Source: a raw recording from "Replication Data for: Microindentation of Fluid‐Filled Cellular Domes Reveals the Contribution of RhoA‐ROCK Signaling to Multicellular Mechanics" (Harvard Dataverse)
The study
Cultured cell monolayers form fluid-filled domes where they lift off the dish. The authors indent domes with a micro-tensiometer to examine RhoA-ROCK signalling in multicellular mechanics. Cell type and species are not stated; a lab sheet suggests iPSC-derived choroid-plexus-like epithelium (inferred).

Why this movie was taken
It belongs to a permeability assay with 4 kDa dextran, in which nine fields were each recorded twice at '0hr' and twice at '2hr' of Rho activation, with no untreated time-matched control. This is field 4, second '0hr' run, begun 12 min after the first began. It is taken as baseline, but whether activator had just been added is not recorded. Live top view; grey is 488 nm-excited fluorescence, inferred to be dextran, so darker areas have less dye in the optical section. There is no recorded cell label, domes are not annotated, and the bright specks are unidentified. Single confocal plane, 4x/0.2 NA, 3.04 µm/pixel, field 3.1 mm wide; 4 frames, 78 s apart, 0 to 234 s. Dextran and drug addition times are not recorded; no stimulus is recorded during the movie. Contrast is fixed within the movie, with the brightest specks clipped; brightness cannot be compared between movies.

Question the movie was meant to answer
How is the dextran signal distributed across this field at baseline, and does it change over about 4 min?

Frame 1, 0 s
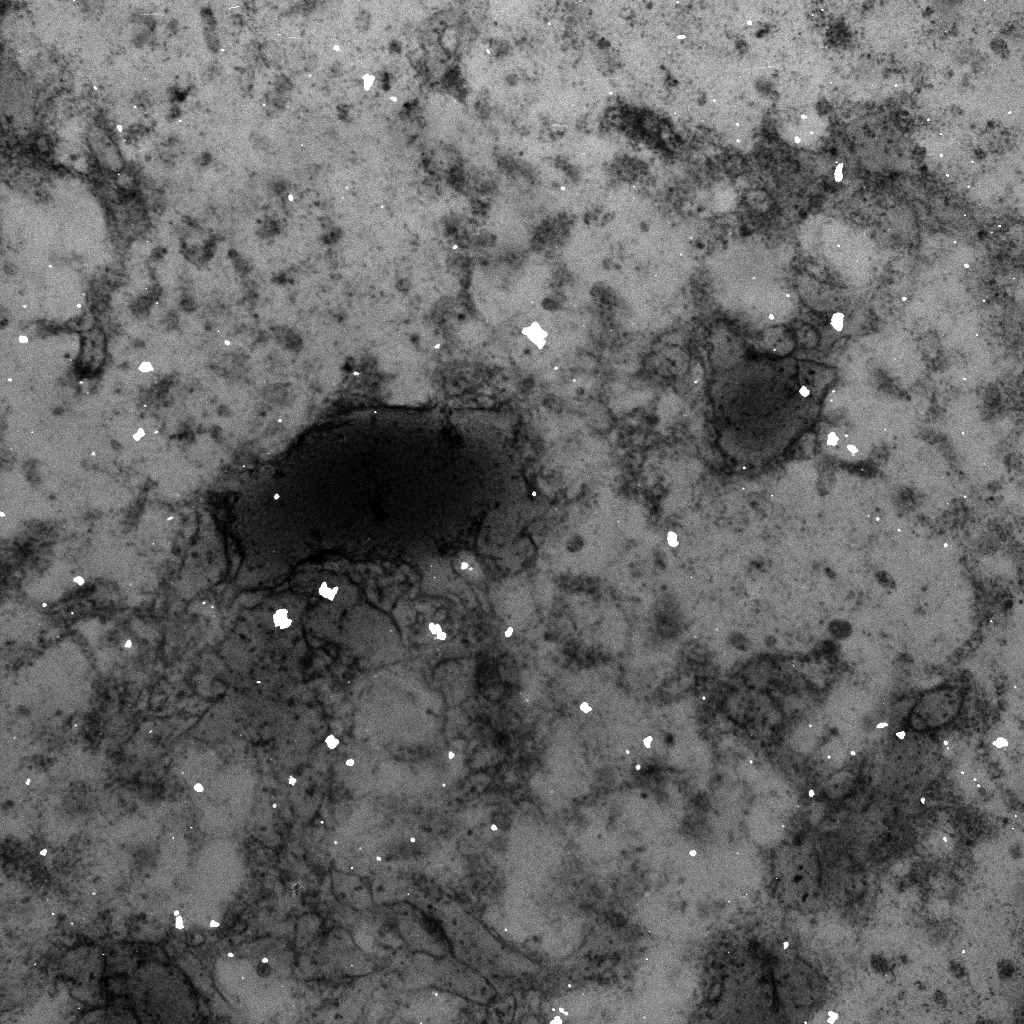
The system is a cultured epithelial sheet, probably choroid-plexus-like, whose tight junctions separate the medium above from the fluid beneath. In dome-forming epithelia generally, cells drive fluid from their apical to their basal side, and the trapped fluid lifts the sheet from the dish (PMC10690596). A dome therefore depends on both active transport and sealed junctions. Choroid plexus is unusual, because its Na,K-ATPase and NKCC1 sit on the apical membrane (PMC11048166) and it secretes cerebrospinal fluid apically, so the pumping direction here is unknown. RhoA acts through ROCK to raise actomyosin tension, which can stiffen the sheet but also strain junctions; the 4 kDa dextran tests whether the paracellular route leaks.

At this nominal baseline, the culture holds one large compartment, about 0.95 by 0.5 mm, that largely excludes dextran, and a smaller, less dark one of roughly 0.35 mm; partly dark areas also reach the lower edge of the field. The large compartment is bounded by sharp folds along much of its outline but grades gently into brighter medium at one end. This suggests a fluid-filled dome with an intact barrier, though thick tissue displacing dye would also look dark. Intermediate darkness could mean partial dye entry or, with this thick optical section, dye lying above or below a shallow lumen. Thin dark strands beside the large compartment are probably folded or crowded cell sheet, and the mottling elsewhere is probably cells or clumps displacing dye. One frame cannot show whether dye is entering.

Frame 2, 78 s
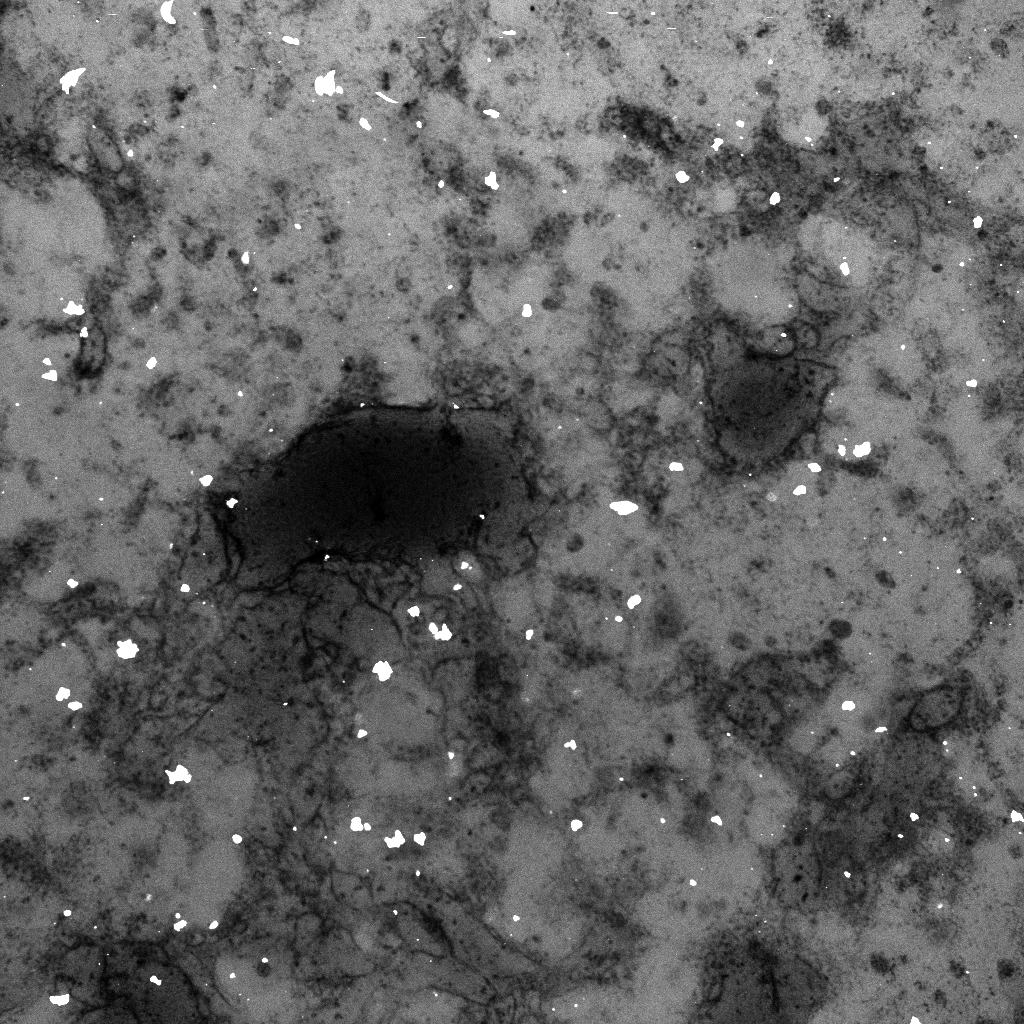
The sheet is holding its dextran distribution steady: over 78 s the large compartment stays dark, the smaller one keeps its intermediate level, and neither outline visibly swells, shrinks or fills in. The whole field dims by about 2%, and both compartments dim with it, so this is not dye crossing the barrier. Free 4 kDa dextran would diffuse about 0.15 mm in this time (from the diffusion coefficient quoted in PMC3821608), so an open tear into a fluid-filled lumen should have brightened or blurred its margin. The unchanged edges therefore argue against a large breach, but slow seepage through tight junctions could be too small to see yet, and solid tissue displacing dye would look equally static. The strands beside the large compartment also keep their shape, so no contraction or collapse of the sheet is apparent.

The clearest change is above or on the sheet: the area covered by bright specks nearly doubles, and large clumps rise from 27 to 59, although the field has dimmed. Loose debris or dye aggregates are probably settling or drifting into the focal plane. Only about one speck in ten holds its place while the tissue does not move. One of these, in a small dextran-rich pocket just beyond the large compartment's folded edge, may be stuck to the sheet.

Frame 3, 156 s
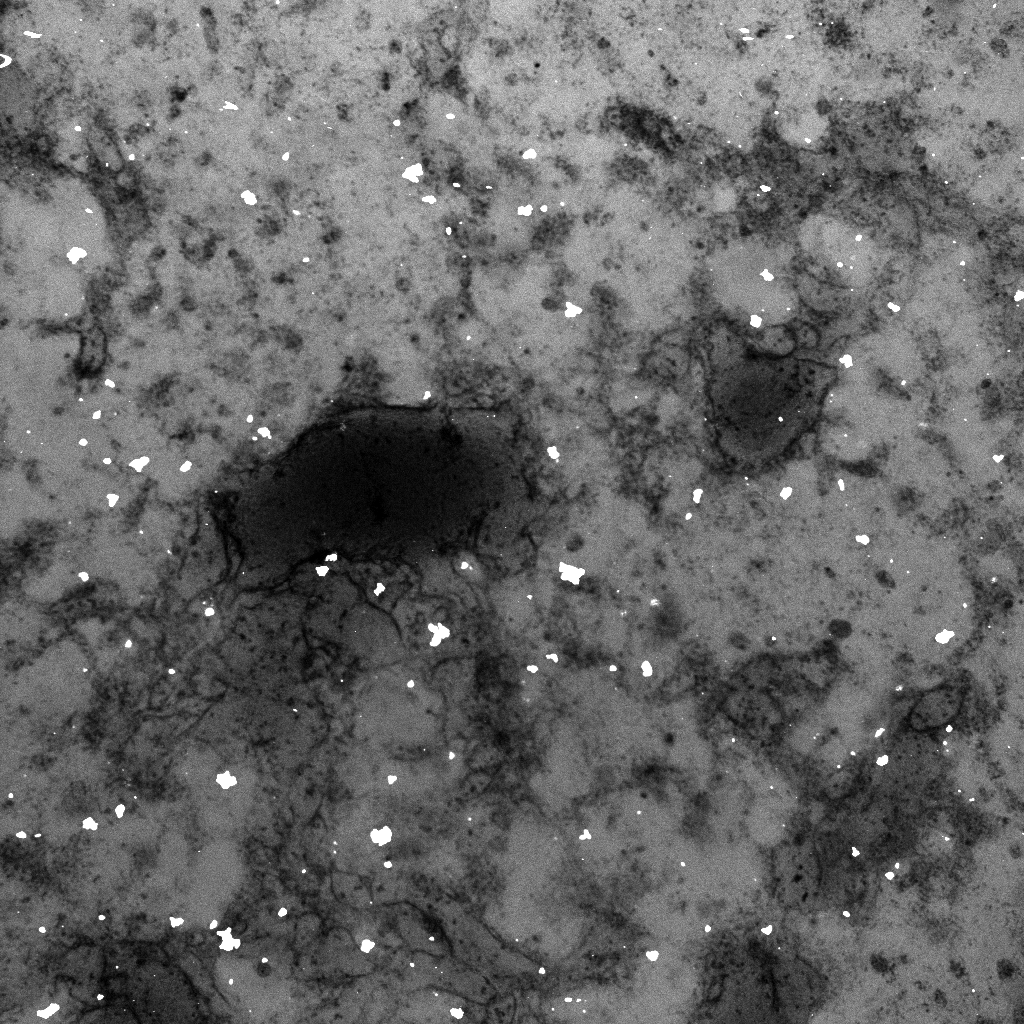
The sheet still shows no visible change: over another 78 s the large compartment keeps excluding dextran, the smaller one stays at its intermediate level, and the adjoining folds hold their shape. No contraction, collapse or refilling is visible. The field regains about 2% of its signal, most strongly in the part farthest from the dark lower-edge areas, and the compartments follow their surroundings.

The large compartment is darkest near its middle and lightens over about 0.2 to 0.3 mm toward its ends, and this gradient has persisted. It may reflect dome geometry, with the thick optical section including more dyed medium where the roof slopes down. The persistence is only modest evidence against dye spreading in from an edge: free 4 kDa dextran diffuses about 0.2 mm in 156 s, and would need some 13 minutes to cover half the compartment's length. Likewise, the smaller compartment is probably shallower, or took up dye before recording, rather than filling quickly now. Slow junctional leakage remains possible.

Speck coverage now barely rises, so the rush of new particles over the first interval has slowed. The speck in the pocket beside the large compartment is again in place while most others have moved, supporting attachment to the tissue.

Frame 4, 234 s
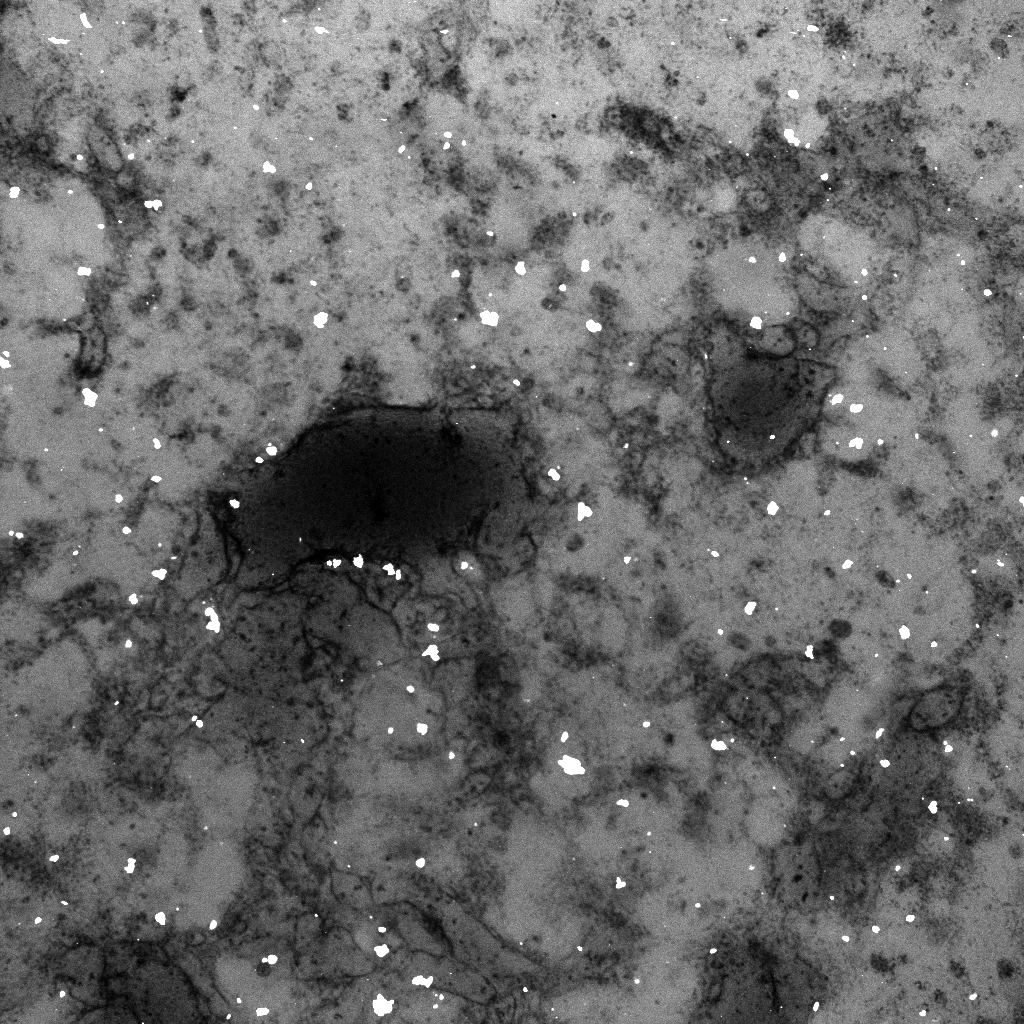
The sheet ends the recording as it began. The large compartment still excludes dextran, the smaller one keeps its intermediate level, and the folds hold their shape, so no dome growth, collapse or fast filling is visible over 234 s.

The field is now about 4% brighter than at the start, by nearly 6% in one part and only about 1% in the opposite part. Another field of the same run drifts in much the same way, so this is more likely illumination, focus or dye in the bulk medium than leakage. After allowing for it, signal in the large compartment has risen by no more than about 0.5% of that in the surrounding area, and in the smaller one by even less. Even that small rise could be stray light from the brighter medium.

Specks are still accumulating, now mostly small ones. Several line up along the folded margin of the large compartment, where fewer sat before, while its interior stays almost free of them. Drifting particles may be catching against a raised wall, though this does not tell a fluid-filled dome from solid tissue.

At this nominal baseline, dextran is unevenly distributed but its pattern is stable. That argues against a large breach, while slow paracellular leakage remains untested over four minutes.

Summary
In dome-forming epithelia, cells move fluid toward their basal side (PMC10690596). Tight junctions retain the fluid, which lifts the sheet where it detaches from the dish. Choroid plexus instead carries Na,K-ATPase apically (PMC11048166), so if this culture is choroid-plexus-like, its pumping direction is uncertain. RhoA-ROCK helps set the actomyosin tension on both sheet and junctions, and excluded 4 kDa dextran suggests the barrier is holding.

At 0 s this culture has one strongly dextran-excluding compartment, about 0.95 by 0.5 mm, and an intermediate one of about 0.35 mm. Partly dark areas also reach the lower edge of the field. Strands, probably folded sheet, lie mostly along one side of the large compartment.

At 78, 156 and 234 s, outlines, shading and strands stay in place, with no visible swelling, collapse or filling. Specks change most: their covered area roughly doubles, mainly between 0 and 78 s, and only about one in ten stays in place between frames. Particles are probably settling or drifting over a stationary sheet; some have gathered along the large compartment's edge by 234 s. The dark compartments are probably fluid-filled domes, but a top view cannot exclude solid tissue.

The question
Partly answered. All four frames show uneven dextran: abundant over most of the field, lowest in the large compartment, and intermediate in the smaller one and the partly dark lower-edge areas. Overall signal dips about 2% at 78 s and ends about 4% above its start, unevenly across the field, and another field of the same run drifts similarly. Allowing for this, the pattern is unchanged: the large compartment gains at most about 0.5% of the surrounding signal, which stray light could explain. A wide opening into a fluid lumen is therefore unlikely, particularly since free dye could diffuse half the large compartment's shorter width in three to four minutes. The movie cannot measure slow junctional leakage, show how dye entered before recording, or establish that the dark areas are fluid. Nor can it show a Rho effect: activator timing is unrecorded, and the study lacks an untreated time-matched control.

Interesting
1. Small darker patches inside the large compartment, one near its centre and one near its upper margin, hold position in every frame. They could be cell clumps on a dome roof or tissue spanning the lumen. Their persistence is clear, their identity a guess. Confocal stacks with membrane and nuclear labels would tell.

2. Strands are several times denser along one side of the large compartment than elsewhere around it. They may be slack sheet left by an earlier, larger dome, or folds from uneven contraction. Confidence in either cause is low, because no folding was seen. Hours of imaging with an actin label, with and without ROCK inhibition, would separate these.

3. Several smooth, dextran-rich patches and small outlined loops keep their shape throughout. They could be bare dish, thin sheet, or domes already filled with dye, and filled domes would mean that counting only dark domes underestimates leakage. I am confident they persist, not of what they are. Imaging from before dextran addition, then staining nuclei and ZO-1, would test this.

